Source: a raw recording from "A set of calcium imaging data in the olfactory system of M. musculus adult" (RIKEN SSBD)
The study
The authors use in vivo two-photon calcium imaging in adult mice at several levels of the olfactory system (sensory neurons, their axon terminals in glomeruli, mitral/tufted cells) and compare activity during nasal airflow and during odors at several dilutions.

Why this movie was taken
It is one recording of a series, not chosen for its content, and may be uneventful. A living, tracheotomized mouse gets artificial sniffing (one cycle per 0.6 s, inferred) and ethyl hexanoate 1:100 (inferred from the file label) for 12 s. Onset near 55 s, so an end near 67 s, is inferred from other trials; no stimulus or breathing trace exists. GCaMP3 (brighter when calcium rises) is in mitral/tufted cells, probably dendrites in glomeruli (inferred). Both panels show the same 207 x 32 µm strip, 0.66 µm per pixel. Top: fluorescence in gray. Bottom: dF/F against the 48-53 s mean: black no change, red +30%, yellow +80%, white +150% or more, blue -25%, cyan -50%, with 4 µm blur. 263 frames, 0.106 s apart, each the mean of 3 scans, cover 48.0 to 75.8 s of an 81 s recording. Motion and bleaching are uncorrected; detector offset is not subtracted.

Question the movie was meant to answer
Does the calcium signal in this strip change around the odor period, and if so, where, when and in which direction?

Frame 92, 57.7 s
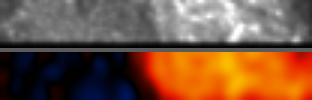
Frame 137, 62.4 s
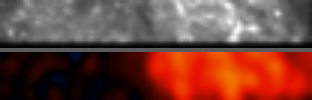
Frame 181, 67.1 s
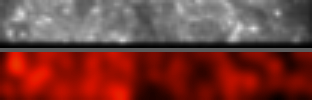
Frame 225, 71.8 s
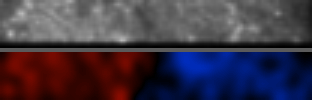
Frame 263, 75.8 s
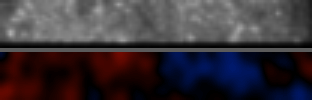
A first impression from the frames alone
A glomerulus that did not respond strongly during the odor is excited at its end, over several sniffs. Frames: mitral/tufted calcium climbs from about 11% at 66.9 s to 41% at 67.3 s and 44% near 68.5 s, then decays over seconds with 0.6 s crests, just as the original responders lose their crest. The notes report the same sequence in three other recordings of this field. Known: off responses are uncommon in bulb glomeruli. Inference: rebound or release from lateral inhibition is one explanation. Another is that the falling odor concentration passes through a range that excites sensory neurons which were blocked, antagonized or driven into depolarization block at 1:100. A larger second crest fits either a washout or a network build-up. A flow change at the valve is not excluded.

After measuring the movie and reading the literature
A quiet smell unit brightens when odor stops
In all four recordings of one field, presumably one mouse, a patch of output-neuron branches in the smell center lost most of its breath-by-breath rhythm early in a strong odor, then brightened to about 33-43% above its starting level when the odor apparently ended; the cause is untested.

First, what could not be tested: no blank valve switch, other dilution, other odor duration or sensory-terminal movie was available. Odor identity, dilution and stimulus times are inferred. The mechanism is therefore open.

The off response is real in 4 of 4 recordings of one field, presumably one mouse. The left territory, probably one glomerulus, stays near baseline early in the odor, then reaches 33-43% at 67.3-69 s while its neighbor falls below baseline. The steepest rise is at 67.04-67.14 s, 0.37-0.47 s after the neighbor's last crest. Nearly all left pixels take part and almost no right ones. It survives registration. Averaging three scans and smoothing cannot make one side rise and the other fall, though they could hide a brief onset transient.

A second feature, missed by the first reader, is narrower. In the first 3.5 s of odor the territory's sniff rhythm falls from 1.6-3.7% to 0.5-0.8%, near noise, in 4 of 4. It does not stay lost: it exceeds the noise limit again in 3 of 4 movies at 58.5-62 s, and in movie 24 only 43% of odor windows lie below the lowest pre-odor window. Mean brightness changes by only -0.5 to -4.0%, so suppression of the mean is not established. The signal also creeps up 4-13% before offset, least in movie 21.

Release from suppression within the bulb leads narrowly (about 48%). A sensory-neuron origin, by concentration-dependent block or rebound, is nearly as likely (about 40%). Against the first, the slow anticorrelation between territories weakens or changes sign after detrending, the territory creeps least where the neighbor declines most, and larger dips do not precede larger off steps (n = 4, so weak). Published glutamate imaging found that suppressed output-cell calcium nearly always comes with suppressed input. Against the second, no brief excitation appears at odor onset, but a fast onset and slow GCaMP3 could conceal it. A valve or flow effect is less likely, not excluded.

The source paper was not readable. The nearest opened paper, PMC13066794, reports anticorrelated ON and OFF patterns in mouse mitral/tufted glomeruli and names rebound excitation after suppression. Off responses are also known in mitral cells and juxtaglomerular cells. What remains new is sniff-resolved timing in a single pair of territories: a modest new case of a known kind.

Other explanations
1. Sensory-neuron origin: falling concentration passes through a range that excites L's input, which 1:100 had blocked, antagonized or put in depolarization block; or odor-inhibited sensory neurons rebound. About 40%. For: loss of airflow rhythm fits blocked sensory neurons; rise at the first odor-poor sniff and seconds-long decay fit washout; the creep could be source depletion; a check favors input. Odor inhibition of mouse sensory neurons is noted, but judged unlikely to be the sole cause of OFF patterns, in PMC13066794. Against: no brief excitation at onset, though a fast onset within one sniff and slow GCaMP3 could hide it.
2. Valve or airflow change at offset, or contaminant in the post-odor line. About 9%. For: L follows airflow before odor, and no blank exists. Against: R shows no comparable rise, no L response at the onset switch, and L was already climbing before the switch.
3. Motion, focus, bleaching or display artefact. About 2%. Against: opposite signs in L and R, registration, four repeats.
4. Optical spill from R. About 1% for the off response: wrong time course and sharp border. Spill could contribute to weak sniff modulation in L during odor: L-on-R slopes are -0.07 to +0.07.

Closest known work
PMC13066794 (iScience 2026; opened): nearest. Two-photon imaging of mitral/tufted dendrites in mouse glomeruli; distinct glomeruli respond after odor, ON and OFF patterns are anticorrelated (about 124 deg), and rebound excitation of glomeruli after suppression is named. Same: readout and inverted ON/OFF pattern. Differs: 5 s odors; in the passages read I saw no tracheotomy, paced sniffing or neighboring-pair sniff timing. What is left as new is only the sniff-resolved timing in one field.
PMC4219419 (opened): mitral cells occasionally gave off responses; none in almost 1000 external tufted cell-odor pairs. Single cells.
PMC3578271 (opened): OFF responses in juxtaglomerular cells, tracking odor duration.
PMC8059884 (opened): suppressed mitral/tufted calcium mirrored in glutamate input.
PMC11908152 (opened): non-monotonic mitral/tufted glomeruli; no offset passage found.
PMC6397952 (opened): mitral/tufted cells selective for concentration decrements.
PMC6597857 (opened): suppression linked to artificial inhalation, including clean air.
PMC7335155 (opened, no matching passage): antagonism in sensory neurons, known from the abstract only.

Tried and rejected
- Motion: registered, effect remains.
- Focus: only an indirect proxy; small decorrelation after offset.
- Duplicates, saturation; spill.
- Averaging and excerpting: three-scan means and light smoothing act equally before, during and after odor and on both sides, so they cannot create a rise of 24-44% on one side only. They blur timing below about 0.1 s, could hide a brief onset transient, and lower sniff amplitudes. The strip shows only two territories, and the 48.0-75.8 s excerpt leaves out the rest of the 81 s recording.
- Onset transient predicted by a concentration window: not seen, while the same window shows R rising.
- Neighbor-driven disinhibition: slow anticorrelation weakens after detrending and trial ordering goes the other way. Dropped as support.
- Mean suppression below baseline: not established. Dropped.
- Larger second crest: only clear in 22.

